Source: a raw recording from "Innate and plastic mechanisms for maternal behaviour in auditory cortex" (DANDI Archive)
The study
Mouse pups away from the nest emit ultrasonic distress calls, and virgin females can learn to retrieve them while co-housed with a mother and litter. The authors imaged calcium in excitatory or inhibitory neurons of female auditory cortex during tones, pup calls and altered calls, asking how much call sensitivity is innate and how experience and oxytocin shape it.

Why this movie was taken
It belongs to a series following one C57BL/6 virgin female through co-housing, with retrieval tested every 12 h; this session was 24 h before her first retrieval. Pitch-shifted versions of a pup call were played; the session name suggests call 71b, listed as a prototype, shifted by 3, 6 and 9 semitones. Sound times are not stored. In vivo two-photon imaging, one grey panel: a calcium indicator (type not recorded) in inhibitory neurons, brighter as calcium rises with firing. Imaging rate 3.9 frames per second; 59.14 s excerpt from raw frames 655-888 of 980, with time counted from the excerpt's start. Running mean of 3 frames (0.8 s), light smoothing, fixed contrast; no motion or bleaching correction. Scale not recorded; the view may be rotated or mirrored. The excerpt was not chosen for its content and may be uneventful.

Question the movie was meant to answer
Do inhibitory neurons in auditory cortex change their calcium signal while pitch-shifted pup calls are played, and if so which cells and when?

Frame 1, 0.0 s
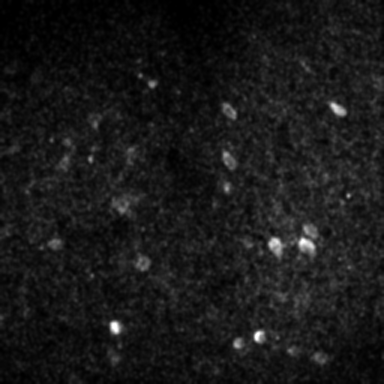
These are inhibitory, GABA-releasing interneurons in the auditory cortex of a living virgin female mouse, the minority that controls how strongly and selectively neighbouring excitatory cells answer sound. Only some two dozen cell bodies stand out, sparsely scattered, as expected for interneurons; the unlabelled excitatory majority fills the dim space between them. Spikes open voltage-gated calcium channels, and the entering calcium brightens the indicator within a fraction of a second, then fades over about a second or more as pumps clear it, so bursts register better than single spikes.

Pitch-shifted pup calls test how far a call can depart from its prototype and still drive these cells. In other work, call-evoked inhibition became better matched to excitation with maternal experience; this female is still a day from her first retrieval.

At this moment several cells hold rings of indicator around darker nuclei, including the elongated pair near the middle of the field, which suggests healthy, nucleus-excluded expression. A handful glow much more strongly, such as the two neighbouring plump cells in the close-up. They may be firing, but higher expression, better focus or an indicator-filled nucleus would look the same. One frame gives resting differences only; activity must be judged by each cell's change over time.

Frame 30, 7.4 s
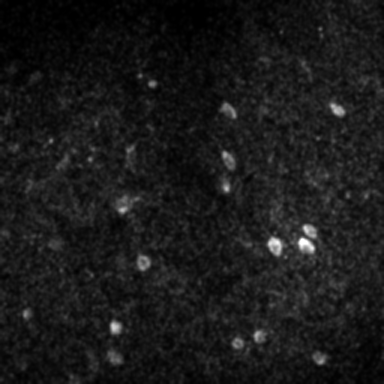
The interneurons are firing on their own schedules rather than as one block. The brightest cell, near the lower left, loses most of its excess signal between about 1.5 and 2.6 s, stays low to about 6 s, then partly recovers by 7.4 s. This is the decay expected when a burst ends and pumps clear calcium, so much of its initial glow was probably activity rather than expression. A round cell in the lower centre instead brightens in two steps to a peak near 4.1 s, then fades over the next few seconds, while its close neighbour only dims mildly.

The cell just above the right plump cell follows a third course: its calcium signal about doubles to a peak near 5.6 s and is falling by 7.4 s, with smaller rises in the left plump cell and in the small cell below the central pair. These three could share an input, while the lower-left cell stays low throughout. Such different courses in nearby cells argue against one common cause such as bleaching.

By 7.4 s the ring-shaped cell left of centre has brightened and a small cell near the left edge has appeared. A common sound could drive these rises, but the ring is also sharper, so a slight focus shift may contribute. Without sound times, none of this can be tied to a call.

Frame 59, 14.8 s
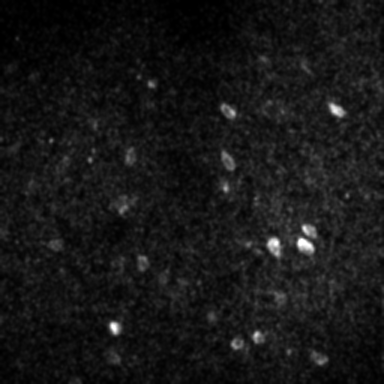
Many interneurons now show a brief, partly shared rise in calcium, on top of their individual rhythms. Most labelled cells dim by about 10 s. By 13.6 s the lower-left cell, the left plump cell, the cell above the right plump cell and the lower-centre neighbours have brightened, along with the diffuse signal around them, which gains about a third and is back down by 14.8 s. The lower-left cell remains bright at that time, perhaps because it fired a stronger or longer burst. The upper-right cell behaves differently, climbing steadily from about 9 s to roughly twice its signal by 14.3 s, as slowly building firing would do.

A common sound input could recruit these cells together, but so could a change in arousal. Brain movement explains less: the labelled cells hold their places and outlines through the rise. Some depth drift is still possible, because the ring-shaped cell left of centre dims and loses its clear ring, the small cell near the left edge disappears, and faint bodies emerge elsewhere. The lower-left cell's large rise is the strongest candidate for firing.

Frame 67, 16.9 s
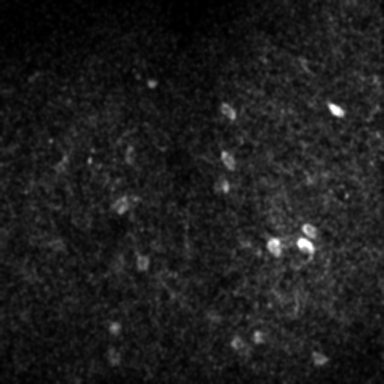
The lower-left interneuron's burst ends while calcium signal builds in the processes between cell bodies. That cell is still bright at 15.1 s, loses most of its excess by about 16 s and is dim by 16.9 s. This second rise and fall strengthens the case for firing, with pumps clearing calcium once spikes stop.

From about 16.6 s the diffuse signal climbs by roughly 40% on both sides of the field, with fine threads emerging around and below the plump pair. These are probably interneuron dendrites and axons, so shared synaptic input or spikes invading many neurites could brighten them together. The elongated cell at the upper right and the cell above the right plump cell also brighten by 16.9 s, but the lower-centre neighbours dim slightly, so the cell bodies do not follow one course.

A depth shift is a weaker alternative. The labelled cells stay where they were, and the right plump cell has been crescent-shaped since the start, so its outline is not evidence of movement. A climb of this size in the diffuse signal over both sides of the field is more easily explained by calcium. Neither explanation identifies a call response.

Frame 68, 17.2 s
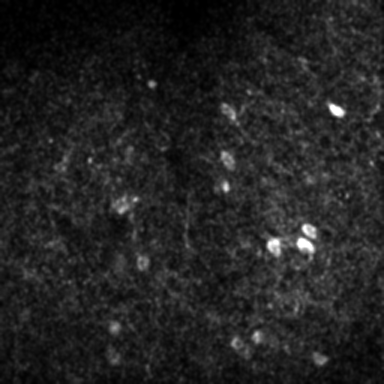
The rise in the interneurons' processes now reaches well beyond the plump pair, and it is joined by some cell bodies but not others. Within a quarter of a second, a long thin process near the middle of the field becomes traceable, another appears to leave the upper elongated cell of the central pair, and short segments emerge below the clumped cell left of centre. The cell above the right plump cell, the clumped cell and the small cell below the central pair brighten too, and the spot beside the clumped cell jumps; it may be a proximal dendrite or part of a neighbour. The lower-left cell stays dim, so this is not a return of its burst.

Shared synaptic drive, or spikes spreading into many neurites, could raise calcium this quickly. A small depth change could help bring a thin process into view, but the labelled cells keep their positions, and the diffuse signal is brightening at once on both sides of the field and in the darker band between them. That is hard to explain by movement alone. A decay in place over the next second or two would favour calcium further.

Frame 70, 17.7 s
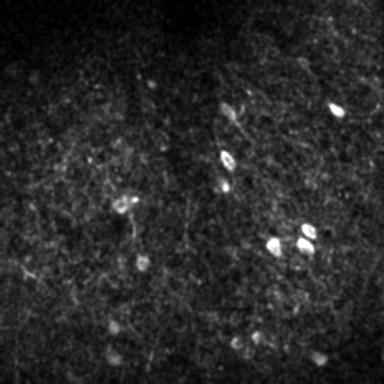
The shared calcium rise in the interneurons peaks, and the lower elongated cell of the central pair probably fires a burst within it. Its signal climbs steadily from 17.2 to 17.7 s, while the upper cell of the pair barely changes in brightness. Spikes opening calcium channels throughout the cell body would produce this rise, and the unequal response argues against one uniform cause.

Around it, the diffuse signal of the processes reaches about 1.7 times its earlier level on the side of the plump pair and about 2.5 times on the opposite side, within a second of starting. The clumped cell and its bright spot, the small ring-shaped cell below it and the cell above the right plump cell brighten strongly, but the right plump cell, the lower-left cell and the right-hand lower-centre cell hardly do. The ring-shaped cell's dark centre is filled by the stronger signal, and a continuous process below the clumped cell and a branched process near the left edge light up without the cells moving sideways.

So large a rise across the neuropil, recruiting some neighbours and sparing others, points mainly to shared synaptic drive or spikes invading many neurites; slight depth movement could still favour particular processes. Arousal, body movement or a sound could have triggered it, and no call response can be assigned.

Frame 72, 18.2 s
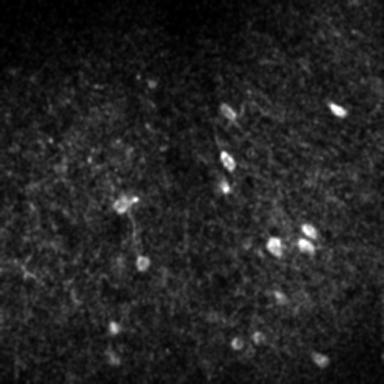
The shared calcium signal in the interneurons' processes is ebbing in place, as the diffuse glow fades across the field between 17.9 and 18.2 s. A fall starting about a second after the rise is what calcium clearance after brief shared activity would give, and it supports the calcium reading of the rise. The right plump cell dims a little while the cell above it stays bright, and the lower-centre pair look clearer as the surrounding glow drops.

The lower-left cell brightens again by 18.2 s while the cell just below it dims with the field, making a new burst possible. A body also emerges below the bright cluster; firing or a small depth change could explain it.

The lower elongated cell of the central pair stays bright after the glow around it starts to fall, as expected if its cell body holds a larger calcium load than the fine processes. A thin process is clearer above it, probably one of its own neurites.

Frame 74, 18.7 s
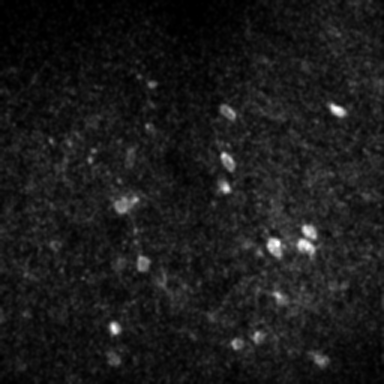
The lower-left interneuron is probably entering another burst: its cell body keeps brightening through 18.7 s while calcium signal falls across most of the surrounding tissue. Calcium entering through channels opened by spikes would produce such a local rise, and its opposite course to the field strengthens the possibility of firing raised at 18.2 s. The cell just below it dims with the field, so the two are not driven together.

Elsewhere the shared rise is nearly over. The clumped cell, its bright spot and the lower elongated cell of the central pair all dim, and the process below the clumped cell fades to a few faint beads, perhaps swellings that hold more indicator. They dim together over about half a second, which fits calcium clearance. A process appears beside the small cell below the clumped one as the branched process near the left edge fades, and the whole field slips sideways by a few percent of a cell width, so a slight movement may also be under way. It is too small to account for the general dimming.

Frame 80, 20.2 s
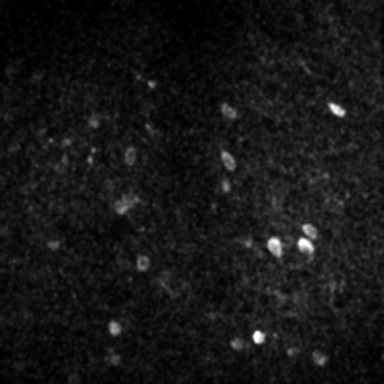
One of the two lower-centre interneurons probably fires a burst just as the lower-left cell's burst ends. Its signal climbs from about 18.7 s to a bright plateau near 19.7 s and is still high at 20.2 s, while its close neighbour dims slightly. A climb this long suggests repeated spikes adding calcium faster than pumps remove it, although the running mean blurs the true onset. The brightness starts on one side and then covers the dark centre as the whole cell body brightens.

The lower-left cell peaks near 19.3 s and then fades while staying in place, as calcium clearance would produce, strengthening the burst reading. The two staggered courses argue against one brief sound driving both cells alike.

The aftermath of the shared event is also fading: the small cell below the clumped one regains its dark nucleus as its signal drops, and the body below the bright cluster dims away. The upper-right cell is the exception, staying bright well after the diffuse signal has returned to its earlier level, so it probably keeps firing or is driven by a longer-lasting state.

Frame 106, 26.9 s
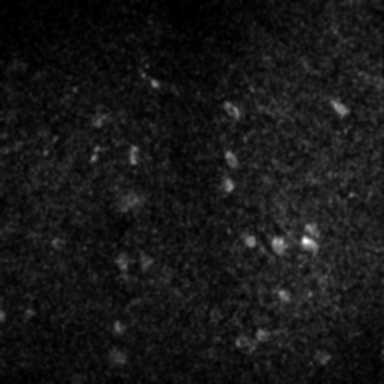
The imaged plane moves within the cortex, so most of the widespread dimming here cannot be read as interneurons falling silent. Between 23.6 and 24.6 s the plump pair loses much of its signal and the lower-left cell fades, while a second body appears beside the small ring-shaped cell, which blurs, and another strengthens next to the left plump cell. By 26.9 s the cells have also shifted together sideways. Silencing would not bring in new bodies or displace old ones; brain movement would do both, though some calcium clearance may be hidden within it.

Earlier changes are better evidence of activity. The lower-centre cell fades from 20.2 s through 23.6 s, mostly before the jump, as expected when a burst ends. The small cell below the central pair brightens by 21.2 s while its neighbours hold steady, so it possibly fired; its second rise at 24.6 s coincides with the movement and is doubtful. The upper-right cell stays bright until 23.6 s, then dims through 25.9 s, too close to the shift to interpret. No call response can be identified.

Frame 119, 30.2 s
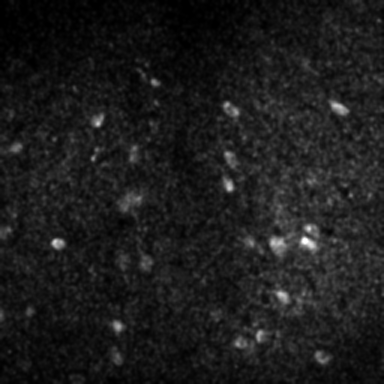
Three interneurons probably fire, each on its own schedule. The cell below the plump pair climbs in steps from 26.9 s, about doubling its signal by 29.2 s and staying bright at 30.2 s. The right-hand lower-centre cell, dim until about 28.2 s, is bright at 28.7 and 29.2 s and fades by 30.2 s, while its partner changes much less. The round cell far to the left, level with the plump pair, stays faint until 29.7 s, then more than doubles within half a second while its outline holds and the diffuse signal around it is flat. Spike-driven calcium entry would produce such separate rises, and their staggering argues against one brief, shared drive.

A broader rise starts at the very end: between 29.2 and 30.2 s the diffuse signal of the processes on the side of the plump pair gains about a third, and the upper-right cell begins to brighten. Shared input or arousal could do this.

The section has not yet returned to its earlier depth: the body left of the plump pair fades, a cell emerges at the left edge, and the lower-right cell regains its ring. The upper-left cell brightens gradually and sharpens, so its rise is ambiguous, and part of the plump pair's recovery probably comes from movement. None of these rises can be tied to a call.

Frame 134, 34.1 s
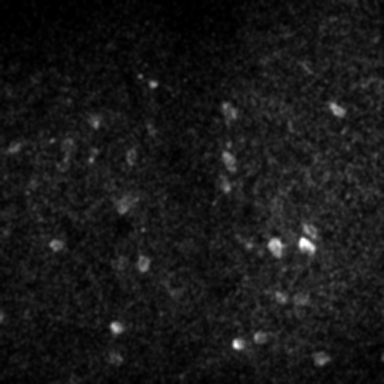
Many interneurons share a broad calcium rise that peaks near 31.5 s and is over by about 33 s. The diffuse signal of the processes on the side of the plump pair reaches roughly a third above its earlier level, and the upper-right cell, the cell above the right plump cell, the small cell below the central pair and the lower-right cell brighten and fade with it. Shared input or arousal could recruit them together. The section is drifting back toward its earlier position over the same seconds, so some recovery of brightness, especially in the plump pair, comes from movement; but cells that fall again by 33 s do not follow that one-way drift.

The far-left interneuron's brief burst ends: its signal falls from about 30.7 s and has lost most of its excess by 33 s while the cell remains in place. That is the decay expected as pumps clear calcium, strengthening the firing reading of its sharp rise, although it settles above its earlier level.

The left-hand lower-centre cell joins the shared rise but then outlasts it, doubling its signal by 31.7 s and holding it to 34.1 s as its partner stays dim. Calcium entry during repeated spikes would sustain this. The cell below the plump pair dims after about 30.7 s, probably clearing calcium. No identifiable call response emerges.

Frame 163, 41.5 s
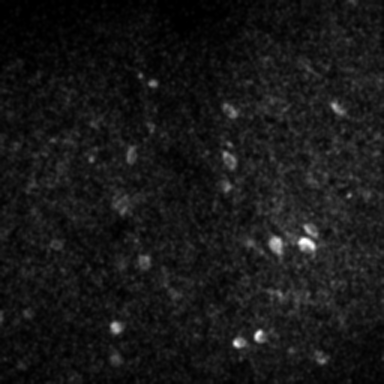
The right-hand lower-centre interneuron shows two separate calcium rises: it is bright by 35.3 s, fades by about 37.4 s, then is bright again from 39.9 to 41.5 s. Repeated bursts, each followed by calcium clearance, probably produce this. Both times its signal about doubles while its outline and position hold. Its partner changes less, staying bright until about 39 s and dimming by 40.4 s before recovering. The two cells tend to move in opposite directions, so a slight rocking in depth cannot be excluded, but the sideways position of the tissue does not follow either rise and the cells keep their shapes, so separate firing fits better.

The lower-left cell is another good candidate for firing: it brightens to a peak near 36.8 s, dips near 37.7 s, rises again by 38.4 s and falls by 40.2 s, with little change in shape.

The far-left interneuron fades over several seconds, slower than clearance after one burst. Other left-side bodies also fade, probably through depth drift. No call response can be identified.

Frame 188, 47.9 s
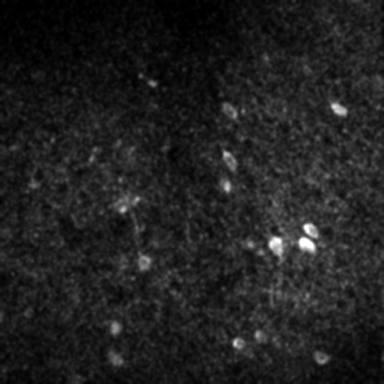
A broad rise in interneuron calcium begins after several quieter seconds. Between 47.1 and 47.9 s the diffuse signal of the processes gains more than half on both sides of the field, the plump pair and the upper-right cell brighten, and the cell just above the right plump cell changes most, from a dim ring to a filled, bright body. Shared excitatory input or a change in arousal could recruit cells and neurites together, as could a sound. The lower-centre pair and lower-left cell do not join strongly, so recruitment is selective.

The labelled cells keep their positions, so this is unlikely to be mainly movement. The process below the clumped cell and threads below the left plump cell reappear, as around 17 s, which fits the same neurites filling with calcium again. The elongated cell on the left sinks into its brighter surroundings; a slight depth change or a true drop in its calcium could each contribute.

Earlier, the right-hand lower-centre cell fades mostly by 43.5 s and its partner dims too by 44.5 s, so calcium clearance in both is plausible.

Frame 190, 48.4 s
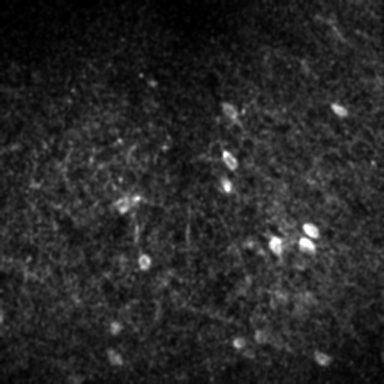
The shared rise in calcium signal is spreading from the cell bodies into the interneurons' fine processes, much as it did around 17 s, and reaches about 1.7 to 2.4 times its earlier level. From 47.9 to 48.4 s, the long mid-field process strengthens, a web of short neurites emerges above the clumped cell, and the upper cell of the central pair gains a process at its lower end. Beside the lower cell of the pair, a faint outline curves around a dark, rounded space, one of several such dark spaces in the glowing neuropil and probably an unlabelled cell body bordered by interneuron neurites. Shared synaptic drive or spikes invading these branches could light them together.

Recruitment remains uneven: the lower cell of the pair, the small cell below it, the clumped cell and the cell above the right plump cell brighten further, while the right plump cell and the upper-right cell dim slightly and the lower-left cell stays low. These are largely the cells that joined, or failed to join, the rise near 17.7 s, which suggests the same interneurons share an input on both occasions. The small ring-shaped cell also brightens strongly. The cells stay in place, so a calcium rise explains the event better than a return to an earlier depth, though slight depth change may affect individual threads. No call response can be assigned.

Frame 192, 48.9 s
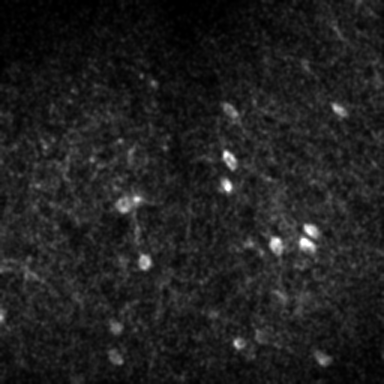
The broad calcium signal in the interneurons' processes is already ebbing, about a second after it rose. From 48.4 to 48.9 s the diffuse glow loses most of its excess on the side of the plump pair and more than a third of it on the opposite side. Calcium clearance after brief shared activity would fit that speed. The lower cell of the central pair and the small cell below it stay bright, as expected if their cell bodies hold more calcium than thin neurites, and the cell above the right plump cell dims only modestly.

The sequence closely matches that of 17.2 to 17.7 s: the mid-field process fades early, the clumped cell and the small ring-shaped cell stay filled with signal, and the branched process near the left edge emerges late. The labelled cells hold their positions, and the diffuse signal changes far more than a small depth shift would be expected to produce, so the repeat more likely reflects the same neurites and cells being recruited in a similar order. A sound, a body movement or a change in arousal could each trigger it, so no call response is shown.

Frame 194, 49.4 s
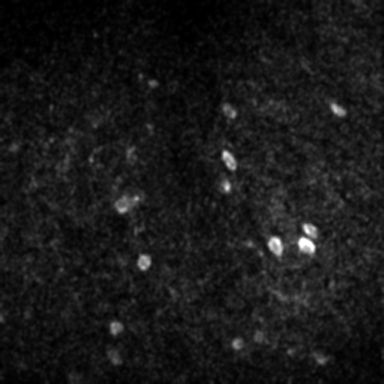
The shared calcium signal in the interneurons' processes is nearly gone. From 48.9 to 49.4 s the diffuse glow falls almost to its earlier level, and the small cell below the central pair and the cell above the right plump cell dim too, as expected from clearance after a brief shared event. The lower elongated cell of the central pair and the small ring-shaped cell instead stay bright, so their firing or their calcium load outlasts the event.

The plump pair brightens as the glow fades, with the left cell opening into a clearer ring, much as it did near 18.9 s. Either these two are released to fire as the shared event ends, or the section now cuts them more centrally; the field slips sideways by a few percent of a cell width at this moment, so slight movement is real.

The process below the clumped cell breaks into faint beads and the branched process near the left edge vanishes. The cell below the lower-left one fades with the field, while the lower-left cell gains only a little, far less than its clear rise after the first event, so a burst there is not established. The repeat still shows no call response.

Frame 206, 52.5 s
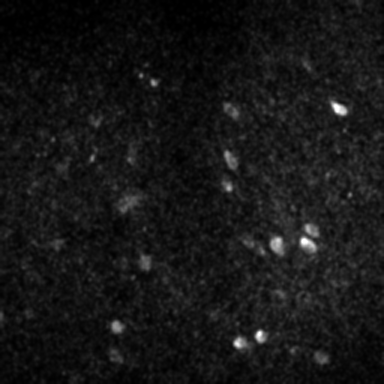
The upper-right interneuron is the best candidate for firing here. Its signal rises sharply from 49.4 to 50.4 s, climbs on to about twice its starting level by 51.7 s and is still high at 52.5 s, while the cell keeps its elongated outline and the plump pair nearby dims. Repeated spikes adding calcium faster than pumps remove it would sustain such a plateau. It was also bright for seconds after the first broad rise, so a delayed, lasting response to the shared event is possible.

The lower elongated cell of the central pair also outlasts the event, holding its signal until about 51 s before falling by 52.2 s. The lower-centre cells join later: the left brightens by about 51 s and the right mainly between 51.5 and 52.2 s. Their rises overlap and their outlines hold, so firing is plausible, but their timing also overlaps a new shift of the tissue. From about 51.5 s the field slips sideways, the small ring-shaped cell blurs and dims, and bodies emerge left of the plump pair, so the final fall of the central-pair cell could be calcium clearance or defocus. No call response can be identified.

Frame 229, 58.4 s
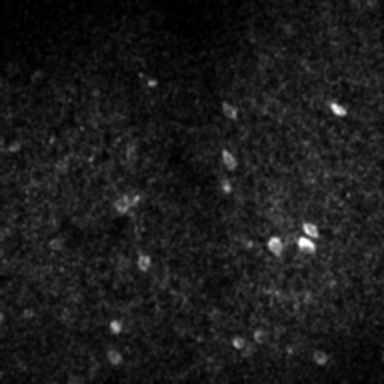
The upper-right interneuron's long plateau ends, and the lower-centre pair also quieten. The upper-right cell dims stepwise from about 53.8 to 57.3 s while keeping its elongated outline. That is slower than clearance after one burst, so its firing probably tapered off, supporting the earlier reading of sustained activity.

A small shared rise interrupts this decline near 53.8 s: the diffuse signal on the side of the plump pair gains about a quarter for a second, and the small cell below the central pair, the plump pair and the cell above it brighten with it. The right-hand lower-centre cell then loses most of its excess by about 54.8 s, while its partner stays bright until 54.3 s and fades mainly by 55.8 s. Such staggered declines fit separate calcium clearance better than one common cause.

Between 57.3 and 58.4 s another broad rise begins, weaker than those near 17.7 and 48.4 s. The diffuse signal climbs by about a third on the left side and somewhat less around the plump pair, the upper-right cell nearly doubles, the cell above the right plump cell brightens, and the clumped cell's bright spot and the process below it reappear, while the cells stay in place. Shared input is the likelier cause, although a body emerging near the left edge suggests some depth change too. No call response can be identified.

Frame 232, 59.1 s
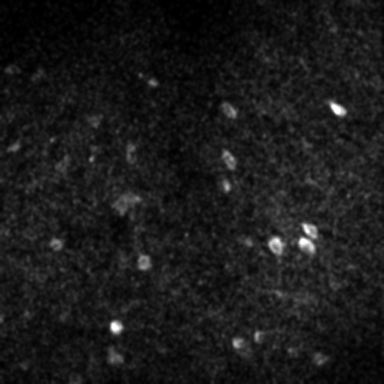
The lower-left interneuron is probably firing, because its cell body brightens steadily from 58.4 to 59.1 s, to nearly twice its signal, as calcium entry during repeated spikes would produce. The cell just below it changes little, and the diffuse signal around both is falling slightly, so the rise is local. It comes just after a broad rise, as this cell's burst near 19 s did, although no comparable burst followed the broad rise at 48.4 s.

The tissue may also be moving a little in depth: the clumped cell blurs, the far-left cell sharpens into a ring as it brightens, and faint bodies emerge toward the upper left. Calcium alone would not exchange structures this way, so the far-left cell's rise is ambiguous.

The upper-right interneuron stays bright with little change of outline, so sustained firing remains plausible. Its bright periods have now accompanied or followed a broad rise three times, which suggests a drive that outlasts the shared event, such as arousal, though a recurring depth could also contribute.

The excerpt ends with several probable bursts but no identifiable call response; sound times and motion correction would be needed to test for one.

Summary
Inhibitory interneurons regulate how strongly and selectively auditory cortex answers sound; spikes let calcium into them, and pumps then clear it. Here the sparse labelled cells largely followed separate courses between a few shared events. The lower-left cell peaked near 13.8, 19.3 and 36.8 s, the right-hand lower-centre cell near 4.1, 20, 35.5, 40.5 and 52.2 s, and the far-left cell at 30.5 s. The upper-right cell was bright from about 17 to 23.6 s and again from 50.2 to 54 s, tapering by 57.3 s. These are probable bursts or sustained firing.

Twice, near 17.7 and 48.4 s, calcium signal rose across the interneurons' fine processes, to about 1.75 times its earlier level on the side of the plump pair and about 2.5 times on the opposite side, and ebbed within about a second. Much the same cells joined both times, such as the lower cell of the central pair, the clumped cell and the cell above the right plump cell, while the right plump cell and the right-hand lower-centre cell hardly changed. Cells stayed in place. Weaker shared rises came near 13.3, 31.5, 53.8 and 58.4 s. A real shift of the imaged plane, from about 24 to 31 s, did the opposite: cells dimmed, moved or appeared while the diffuse signal hardly changed. The two large events are therefore mainly shared activity, with at most a small contribution from movement.

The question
The movie answers this partly. Calcium signal does change in identifiable inhibitory neurons during the session, both singly (the far-left cell at 30.5 s, the right-hand lower-centre cell at 20 s and the lower-left cell at 13.8, 19.3 and 36.8 s are the clearest) and as a group (17.7 and 48.4 s). Whether pitch-shifted calls caused any change is not answered at all, since sound times are missing and no regular, stimulus-like timing can be identified. The broad rises could be evoked by sound, or could accompany arousal or movement; another recording of the same cells at the same stage shows similar rises at irregular intervals. The lack of an identifiable response does not show that these cells ignored the calls.

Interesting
1. The two broad rises recruited the same interneurons to a similar degree, across about sixteen cells. They may share an input that signals arousal or movement. In other work, running onset raised mean interneuron activity in auditory cortex only weakly, because somatostatin cells and others there included both positively and negatively modulated ones (PMC10216262), so selective recruitment is not unexpected. I am fairly sure of the repeated recruitment, but unsure of its trigger. Sound times, filming of the face and body, and a calcium-insensitive reference fluorophore would separate sound, state and residual movement.

2. The upper-right interneuron stayed bright for seconds after the first broad rise, rose again one to three seconds after the second, and brightened with the weaker one at 58.4 s, keeping its elongated outline. It may be a subtype driven by behavioural state, such as a VIP cell, although that identity is a guess. Pupil tracking, then staining for subtype markers in the same cells, would test this.

3. At 48.4 s, interneuron neurites seem to curve around a dark, rounded space beside the central pair, one of several such spaces. This could be perisomatic, basket-like contact on an unlabelled cell, though confidence is low: a chance arrangement or a vessel would look similar. Labelling excitatory cells and inhibitory synapses in a second channel would decide.

